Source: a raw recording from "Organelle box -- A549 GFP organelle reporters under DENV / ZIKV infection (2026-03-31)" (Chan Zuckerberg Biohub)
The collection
Live A549 human lung adenocarcinoma cells, each well carrying one GFP-tagged organelle marker, were imaged in 3D on a spinning-disk confocal in two uninfected wells and in wells given dengue or Zika virus, so that organelles can be compared with and without infection. For this marker, the listed conditions are uninfected (17 fields, wells A4 and B4) and dengue (9 fields, well C4).

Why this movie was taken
It is one uninfected control field, from well B4. Left: GFP-tagged PEX3, a peroxisome marker, as a maximum projection that may not span the whole cell depth; shown with gamma 0.7 and fixed contrast, so the brightest parts can saturate. Right: label-free phase reconstructed from brightfield, one plane. No nuclear, membrane or infection channel is shown. There are 4 frames, at 0, 6, 12 and 18 h after the first frame; 0.352 µm per pixel. Cells can move, divide or detach unseen between frames. Bleaching, drift and focus were not corrected. Fields of one well may overlap and are not independent replicates. The field was not chosen for what it shows.

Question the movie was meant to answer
Without virus, how do the number, brightness and distribution of PEX3-labelled structures, and the number and shape of the cells, compare across the four time points, as a baseline for the dengue fields?

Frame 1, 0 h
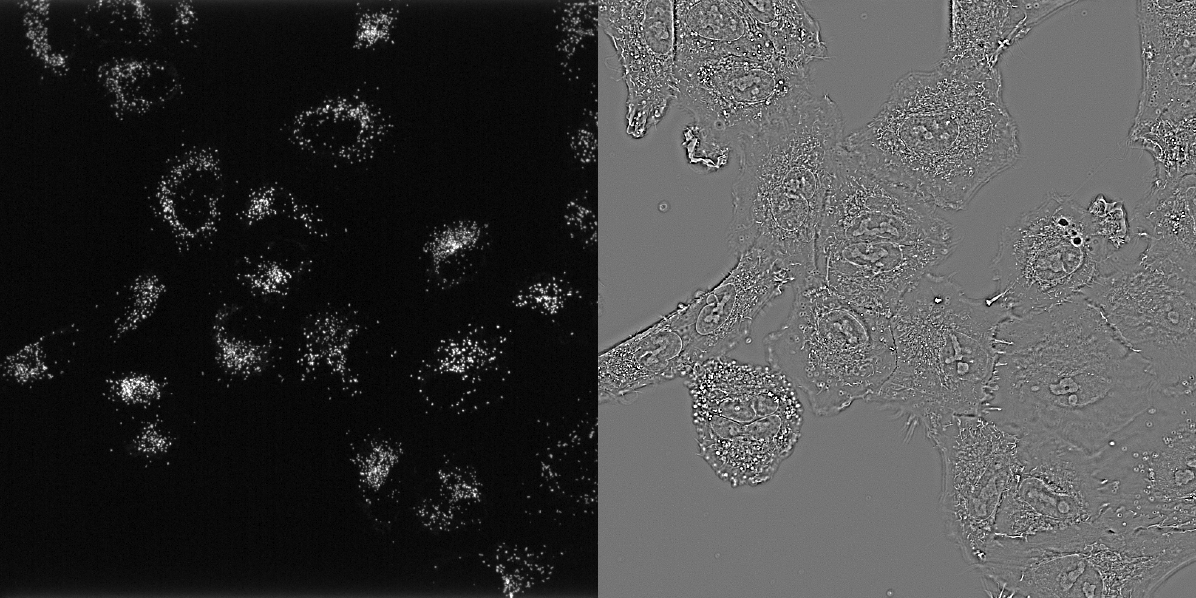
These A549 lung epithelial cells carry GFP on PEX3, a peroxisomal membrane protein that, from other work, docks PEX19 so that new membrane proteins can be inserted. Peroxisomes break down very-long-chain fatty acids, handle hydrogen peroxide and help make ether lipids. They move mainly along microtubules, multiply by growth and fission, and are removed by pexophagy. They also host MAVS antiviral signalling, and flavivirus capsid has been reported to bind PEX19 and reduce peroxisome number (PMC8874546, which doubts that the binding causes the loss), hence the dengue comparison. This uninfected field asks how much the population changes over 18 h without virus.

At the start most cells look healthy: they are flat and well spread, with clear nuclei and nucleoli, joined in islands that cover about 70% of the substrate. Their peroxisomes are numerous, separate puncta, gathered in about 25 clusters, excluded from the nucleus and sparse in the thin lamellae. Some cells ring the nucleus with them, while others gather them on one side, probably near the microtubule-organizing centre. Such variation is therefore present without dengue.

Two places hold nuclei pressed face to face, each with its own peroxisome cluster on the outer side: one in the central island, the other in a rounder body packed with refractile granules. This mirror layout fits recent division, in which peroxisomes gathered at the spindle poles are shared out (seen in other cell lines, PMC2633614), though a binucleate cell is possible. Two small, shrivelled bodies show almost no PEX3 signal and are probably remnants of dead cells.

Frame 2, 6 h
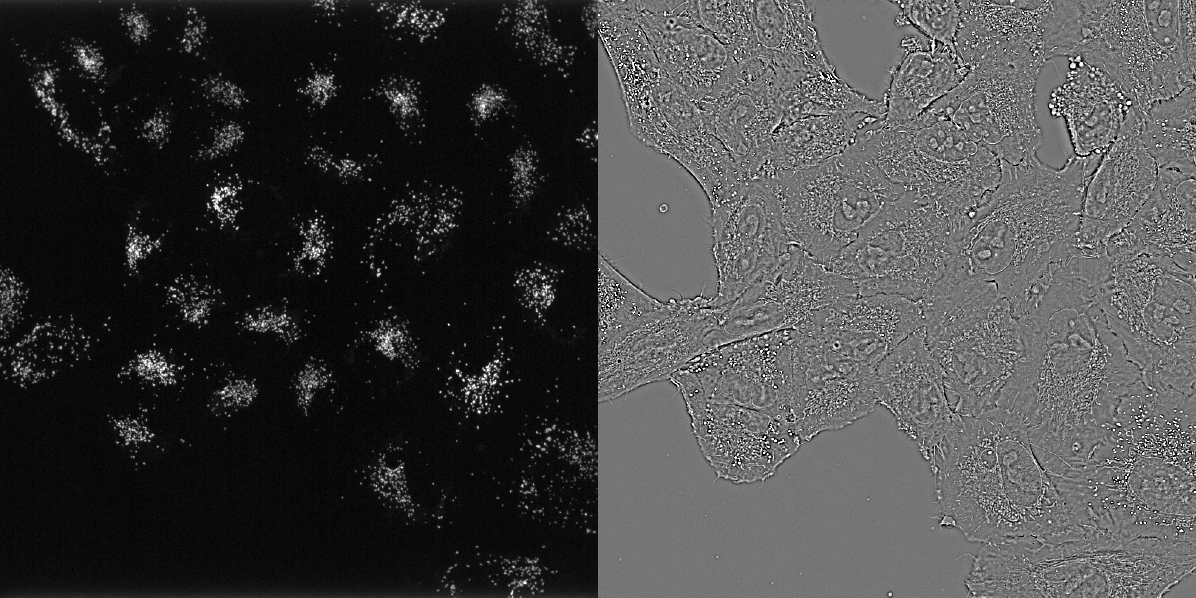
The uninfected cells are closing up into a more continuous sheet, and more of them now occupy the field. PEX3 clusters rise from about 25 to about 36, and cells cover about 81% of the substrate, up from 70%, mainly by bridging the gap between islands. Division, migration into the field or both could explain this, since no mitosis was caught and six hours is too long to trace most cells.

Peroxisomes remain discrete puncta of unchanged typical brightness. Detectable puncta rise by about a third, no faster than clusters, so cell number alone can account for the gain, without proliferation of peroxisomes in each cell. Wide perinuclear rings are fewer and compact clusters beside the nucleus more common, probably because crowded cells have less spread cytoplasm; daughters sharing a parental pool would also have smaller clusters. Where one broad ring stood, two abutting nuclei now carry clusters on their outer sides, together about as bright as that ring, which would fit such sharing.

The granule-packed pair was not dying: it has flattened and joined the sheet, keeping two PEX3 clusters, with a faint border between its nuclei. Elsewhere, a blebbed, contracted cell with a dense PEX3 cluster looks stressed, while another granule-rich cell keeps its peroxisomes dispersed.

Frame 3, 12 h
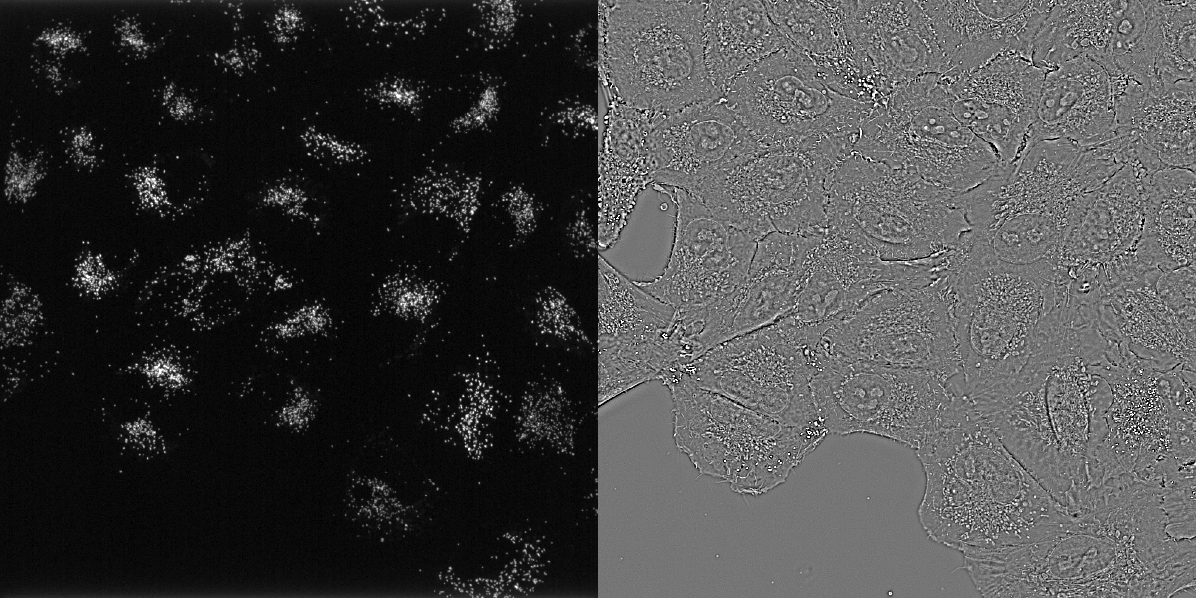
The uninfected cells keep closing the sheet without a general remodelling of their peroxisomes. They have sealed the gap on the upper side and most of the one at the left, where only a small pocket remains, raising cover from about 81% to 87%. The lower margin advances unevenly, by about 10 µm in its middle bay and hardly at all at the left notch, so a free edge remains. PEX3 clusters stay near 35, so spreading and rearrangement may explain this closure more than added cells, though hidden division or migration remains possible.

Peroxisomes are still separate puncta, and typical brightness falls by only about 6%, with no obvious tubulation. One cell at the lower free edge is an exception: its puncta are clearly dimmer than in the cell at that place at 6 h, while its cytoplasm fills with granules. If it is the same cell, pexophagy or falling expression could be the cause, since bleaching should dim its neighbours too.

Arrangement still varies: most cells keep a cluster beside the nucleus, but one broad, patchy array curves around two nuclei in adjoining cells within the crowded sheet. Crowding alone therefore does not force compaction, which weakens my 6 h explanation.

The border within the former granule-packed pair is now sharp, favouring two cells over one binucleate cell. A respread cell with a compact cluster lies where the blebbed cell was, and is probably that cell.

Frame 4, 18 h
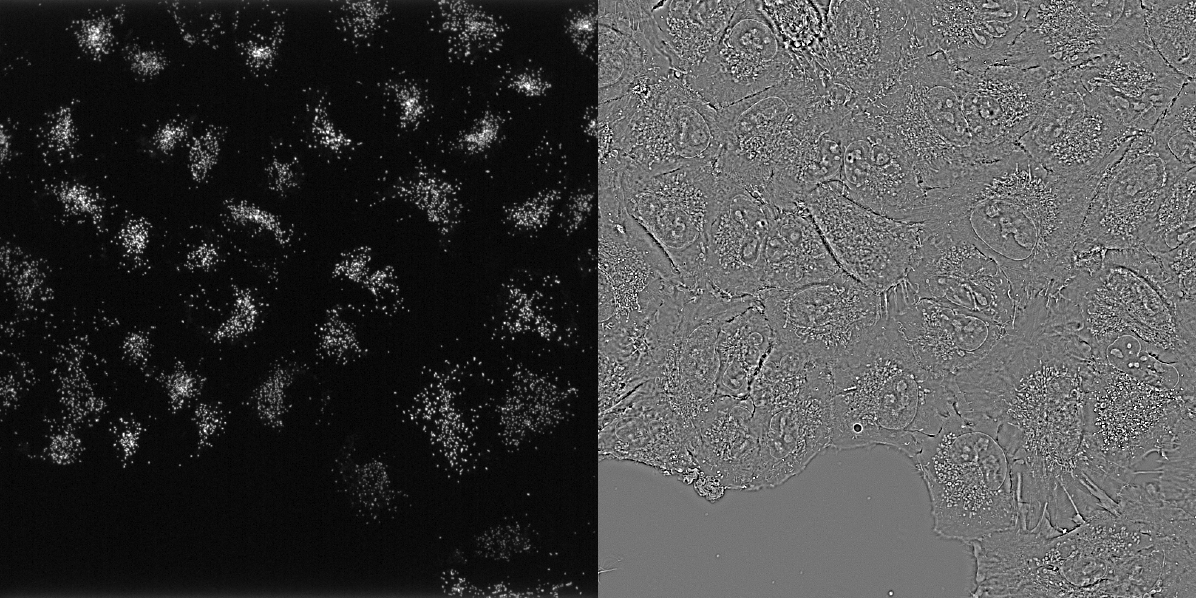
The uninfected cells now pack more densely as they close the remaining gaps. PEX3 clusters rise from about 35 to the mid-forties, with just over half of the gain on the left, where cells fill both notches and advance the free edge by 20-30 µm; its middle moves only about 4 µm. Several small, closely paired cells would fit recent division. In one place a single nucleus with one cluster at 12 h is succeeded by two apposed nuclei with clusters on either side, but no mitosis was caught and migration could contribute.

The patchy perinuclear array has given way to separate crescents and compact clusters, so its cells have moved, divided or repositioned their peroxisomes. In general peroxisomes remain discrete puncta of unchanged typical brightness, without clear tubulation or loss. The dim cell at the lower free edge, however, loses a further 40% of its PEX3 signal, and another dim cluster appears nearby. Because most of the field holds steady, the fading is local to those cells.

Two neighbours at lower right probably keep their identities: one has brighter puncta, now spread wider, while the other stays dense and dim. Such lasting differences probably reflect marker expression rather than infection.

A contracted, granular cell at the upper margin has sparse PEX3 and may be stressed. The dengue baseline must therefore allow for rising cell number, shifting peroxisome layouts, occasional unhealthy cells and isolated cells that lose PEX3 signal.

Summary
PEX3 sits in the peroxisomal membrane, where it helps bring in new membrane proteins. Other work shows that growth, fission and pexophagy set peroxisome number, while microtubules position them. At 0 h, about 25 PEX3 clusters lie in flat, well-spread A549 cells covering 70% of the substrate, with discrete puncta around or beside the nuclei. By 6 h, about 36 clusters occupy a more continuous sheet, and many are more compact. From 6 to 12 h, the cells close the upper gap and most of the left one with little change in cluster number. By 18 h, about 44 clusters share a denser sheet covering 89%, but a lower free edge remains. This roughly 1.75-fold rise is what proliferation alone would give at the 21 h intermitotic time measured for A549 elsewhere (PMC4964947), although no mitosis was caught here and migration could contribute. The peroxisomes shift between rings, crescents and compact clusters without clear tubulation or general loss, while one cell at the free edge dims strongly. The uninfected population therefore changes in density and layout while peroxisome form stays broadly similar.

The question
The movie answers partly. Clusters rise from about 25 (0 h) to 35 (6 and 12 h) and 44 (18 h), while cells become smaller in outline and more tightly packed. Detectable PEX3 puncta rise about 1.7-fold, in step with clusters, so the number per cell shows no trend; true peroxisomes per cell cannot be counted, because puncta crowd together and borders are incomplete. Typical punctum brightness falls by only about 6%, although saturation and incomplete depth limit this comparison. Distribution varies between cells in all four frames, with fewer broad rings after 0 h. Two other uninfected fields, one from each well, behave alike: puncta rise 1.7- to 1.8-fold as the sheet closes, and the one from this well holds a cell with an apparent metaphase plate. A dengue comparison should normalise to cell number and local density, and use several fields and wells; this single field cannot establish the baseline.

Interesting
1. A lower-right cell probably keeps unusually bright, well-separated puncta from 0 to 18 h without obvious division. They stay brighter than the field's typical puncta although they dim by about a fifth; larger peroxisomes cannot be resolved here. It may have high PEX3 expression or slowed cycling. Confidence is moderate for persistence, low for cause. Frequent imaging with PMP70 and catalase staining and a cell-cycle reporter would test this.

2. Divisions may leave mirror pairs: two nuclei face to face with peroxisomes on the outer sides. The granule-packed body and a central pair show this at 0 h; the former flattens by 6 h, with a faint border that is sharp by 12 h. Further pairs appear at 6 h, where one broad ring had been and with similar total PEX3 signal, and at 18 h, where one nucleus had been. This would fit peroxisomes being shared between daughters. Confidence is moderate for two cells, low for division timing. Nuclear and membrane labels imaged every few minutes would test this; lipid-droplet or lamellar-body stains would identify the granules.

3. A cell at the lower free edge, probably the same one throughout, loses about two thirds of its PEX3 signal between 0 and 18 h while its cytoplasm becomes granular. Typical brightness across the field barely falls, which argues against bleaching; its sharp puncta argue against simple defocus. Pexophagy, dilution or falling expression could explain it. Confidence is moderate for the fading, low for cause. Full-depth tracking with a pexophagy reporter and autophagy inhibition would separate these.

